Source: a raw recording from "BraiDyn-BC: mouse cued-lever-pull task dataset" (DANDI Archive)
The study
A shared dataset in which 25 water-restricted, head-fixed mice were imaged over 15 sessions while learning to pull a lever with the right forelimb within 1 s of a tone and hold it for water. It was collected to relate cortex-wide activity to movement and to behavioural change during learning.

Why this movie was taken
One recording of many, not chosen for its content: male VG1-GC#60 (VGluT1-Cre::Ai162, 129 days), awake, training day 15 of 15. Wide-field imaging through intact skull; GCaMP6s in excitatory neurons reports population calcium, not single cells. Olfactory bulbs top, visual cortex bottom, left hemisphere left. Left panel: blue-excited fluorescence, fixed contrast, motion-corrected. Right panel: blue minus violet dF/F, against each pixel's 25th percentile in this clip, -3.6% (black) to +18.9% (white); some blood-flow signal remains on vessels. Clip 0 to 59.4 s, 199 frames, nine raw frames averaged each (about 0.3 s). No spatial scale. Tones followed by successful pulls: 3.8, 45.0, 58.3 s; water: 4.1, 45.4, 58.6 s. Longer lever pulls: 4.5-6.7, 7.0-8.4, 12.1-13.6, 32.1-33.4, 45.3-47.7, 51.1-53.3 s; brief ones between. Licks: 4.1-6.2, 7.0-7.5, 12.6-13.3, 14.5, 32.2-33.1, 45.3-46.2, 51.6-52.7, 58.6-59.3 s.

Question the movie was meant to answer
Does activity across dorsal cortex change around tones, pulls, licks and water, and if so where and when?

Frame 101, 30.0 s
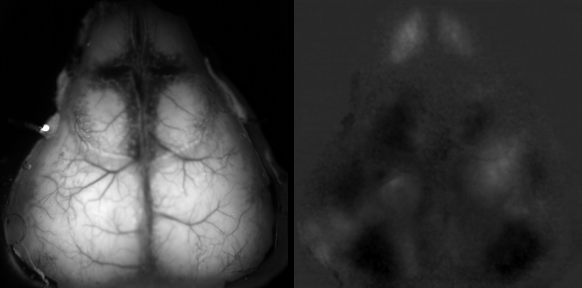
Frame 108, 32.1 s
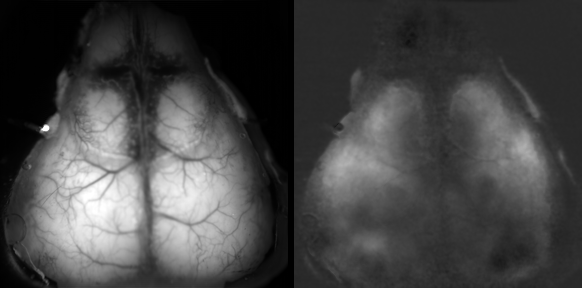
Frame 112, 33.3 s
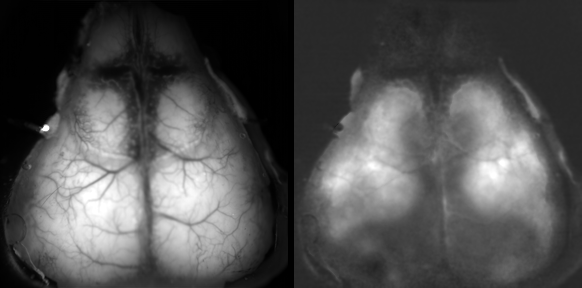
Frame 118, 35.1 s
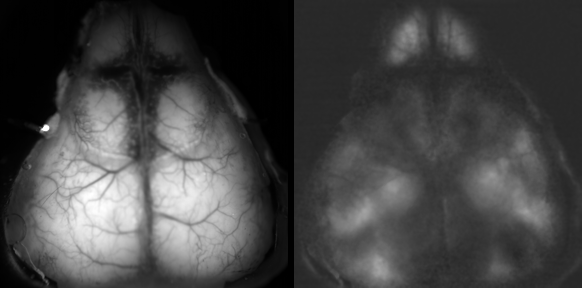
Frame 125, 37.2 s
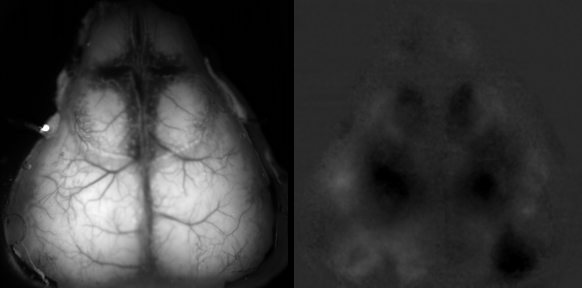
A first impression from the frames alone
Olfactory bulbs fall quiet late in licking and rebound after it, against the rest of the movement response. Seen: the bulbs are near or below reference at 32.1-33.3 s, while frontal and somatosensory cortex are strongly active and the mouse licks. They are among the brightest regions by 33.9 s, after the last lick at 33.1 s. The same order recurs after the licks ending at 46.2 s (bright at 47.4 s) and 52.7 s (bright at 54.3 s), and the bulbs drop below reference during licking at 59.4 s. In two of these pulls the return begins before lever release, so release is an unlikely trigger. Established: bulb input follows nasal airflow, and licking and breathing rhythms are coordinated. Inference: licking may restrict or re-time sniffing, and renewed sniffing may drive the rebound. The bulbs would then report a breathing phase that the task log does not contain.

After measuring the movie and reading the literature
One mouse's olfactory bulbs surge after licking
In one mouse the olfactory bulbs dipped briefly during each of seven licking bouts and rose after the last lick, but other recordings lacked the dip, a late peak also follows movements without licking, and breathing, the suspected cause, was not measured.

The tests that would decide the cause, nasal airflow and pupil, could not be run, and the available replication mostly goes against a general lick effect. The dip is absent in three of three other lick movies: bulbs rise after 30 of 31 first contacts.

What is seen in the main movie is real. During the bout at 32.2-33.1 s, somatosensory cortex reaches 13-14% and frontal cortex 9%, while both bulbs stay near zero; within 1.5 s of the last lick they reach 9-12%. Seven of seven testable bouts show a fall after the first lick (p=0.026) and a rise after the last (p=0.002). But the bulbs are lowest before licking, at 31.8 s, and lowest in the clip at 42.9 s without licks. The lick-related part is a notch in a rising response, and in the longest bout recovery begins while licking continues.

Optical causes are unlikely: the blue channel shows the same events and measured shifts predict only 0.2-0.4%. Nine-frame averaging and slow indicator limit timing to about 0.3 s and hide sniff cycles. The violet trace was not readable.

The late peak follows the last lick in 16 of 16 longer bouts over four movies and three mice. This is not specific to licking. A model using only cortex and lever signals peaks after the last lick in 15 of the same 16 bouts, and the bulb peaks after release in 27 of 30 lick-free pulls. Beyond that model, a rise remains in mouse #60 on both task days (main: none of 189 shifts as large; day 4 p=0.048), and a dip only in the main movie (p=0.016). Neither other mouse shows an excess (p=0.16, 0.56). The rest movie of mouse #60, without licks, has dips as large as any here, one of them during a pull. Its lag behind somatosensory cortex is 0.0 s against 0.6 s in the task, but the ranges touch and day 4 lies between.

So the general pattern is best read as a bulb signal delayed behind movement or arousal (about 55%, inference), in line with the source paper's remark that OB traces match pupil dilation. A lick or swallow effect on sniffing in mouse #60 remains possible (about 25%); bulb-wide activity is known to reflect sniffing without odour. Nearest known paper is the source itself; what is left as new is a small lick-aligned notch and surge in one mouse. My search covered open papers only. Last-lick averages over all sessions, with pupil and nose video as regressors, would settle it.

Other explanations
1. Licking or swallowing restricts or re-times sniffing, with renewed nasal flow after (about 25%, mouse #60). For: model-corrected dip (p=0.016) and rise in the main movie, rise on day 4 (p=0.048); three of four long lick-pulls have early bulb values 0.6-1.2 against 3.8-10.4 in lick-free rest pulls with similar S1, though starting levels differ. Against: no dip in 3 of 3 other lick movies; no model-corrected effect in either other mouse; lick regressor adds only 1-4% variance (p=0.039, 0.039, 0.58, 0.59). Decisive test, nasal airflow, cannot be run.
2. Spontaneous sniff bouts coinciding with licks (about 15%). For: rest movie has 18 fall-and-rise events of at least 1.5% against 11 in main, including 7.5 s (6.5% down and up) and 35.7 s during a lick-free pull. Against: 7 of 7 notches aligned, p=0.026 uncorrected.
3. Lever release (low as sole trigger). Upturn precedes release at 46.5 and 52.8 s; mean change after lick-free release is -0.8 (main) and +0.2 (rest), not significant. But peak time after lick-free release is positive in 27 of 30.
4. Blood flow or motion (about 5%). See artefact checks; the violet trace itself could not be read.
5. Odour or water at the spout: untested. The 32 and 51 s bouts had no water drop.

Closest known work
Nearest: PMC12307678 (opened in passages): same data set, OB follows a pupil-like time course around pulls. Left as new: only the last-lick alignment and the within-bout dip in mouse #60. 
PMC3610170 (opened in passages): bulb-wide output-neuron activity in head-restrained mice reflects sniff timing without odour; no licking analysis seen. 
PMC7378796 (opened in passages): bulb neurons lock to sniffing without odour; cycle scale, not lick bouts. 
PMC10936853 (opened in passages): mitral-cell inhibition to rewarded odours, weaker without anticipatory licks but odour-locked rather than lick-locked; differs because odour is present. 
PMC4887653 (opened in passages): review suggesting respiration may entrain licking; no bulb imaging seen. 
PMC4053074 (abstract only): bulb LFP follows respiration in rat.

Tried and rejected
Rejected: bulbs lowest during licking (minima fall outside licks in all 4 lick movies); lever release as sole trigger; motion, duplicates, saturation and violet subtraction as source. Rejected from my own first reading: the late peak as evidence specific to licking, since a movement-only model and lick-free pulls give it too. Peak latency versus bout duration (slope 1.0, SD 0.48 v 0.87 s for release, 37 bouts) is not used because the search window is tied to the last lick. Not run: airflow, pupil, violet trace, other sessions. Tests are post hoc, few bouts, uncorrected.

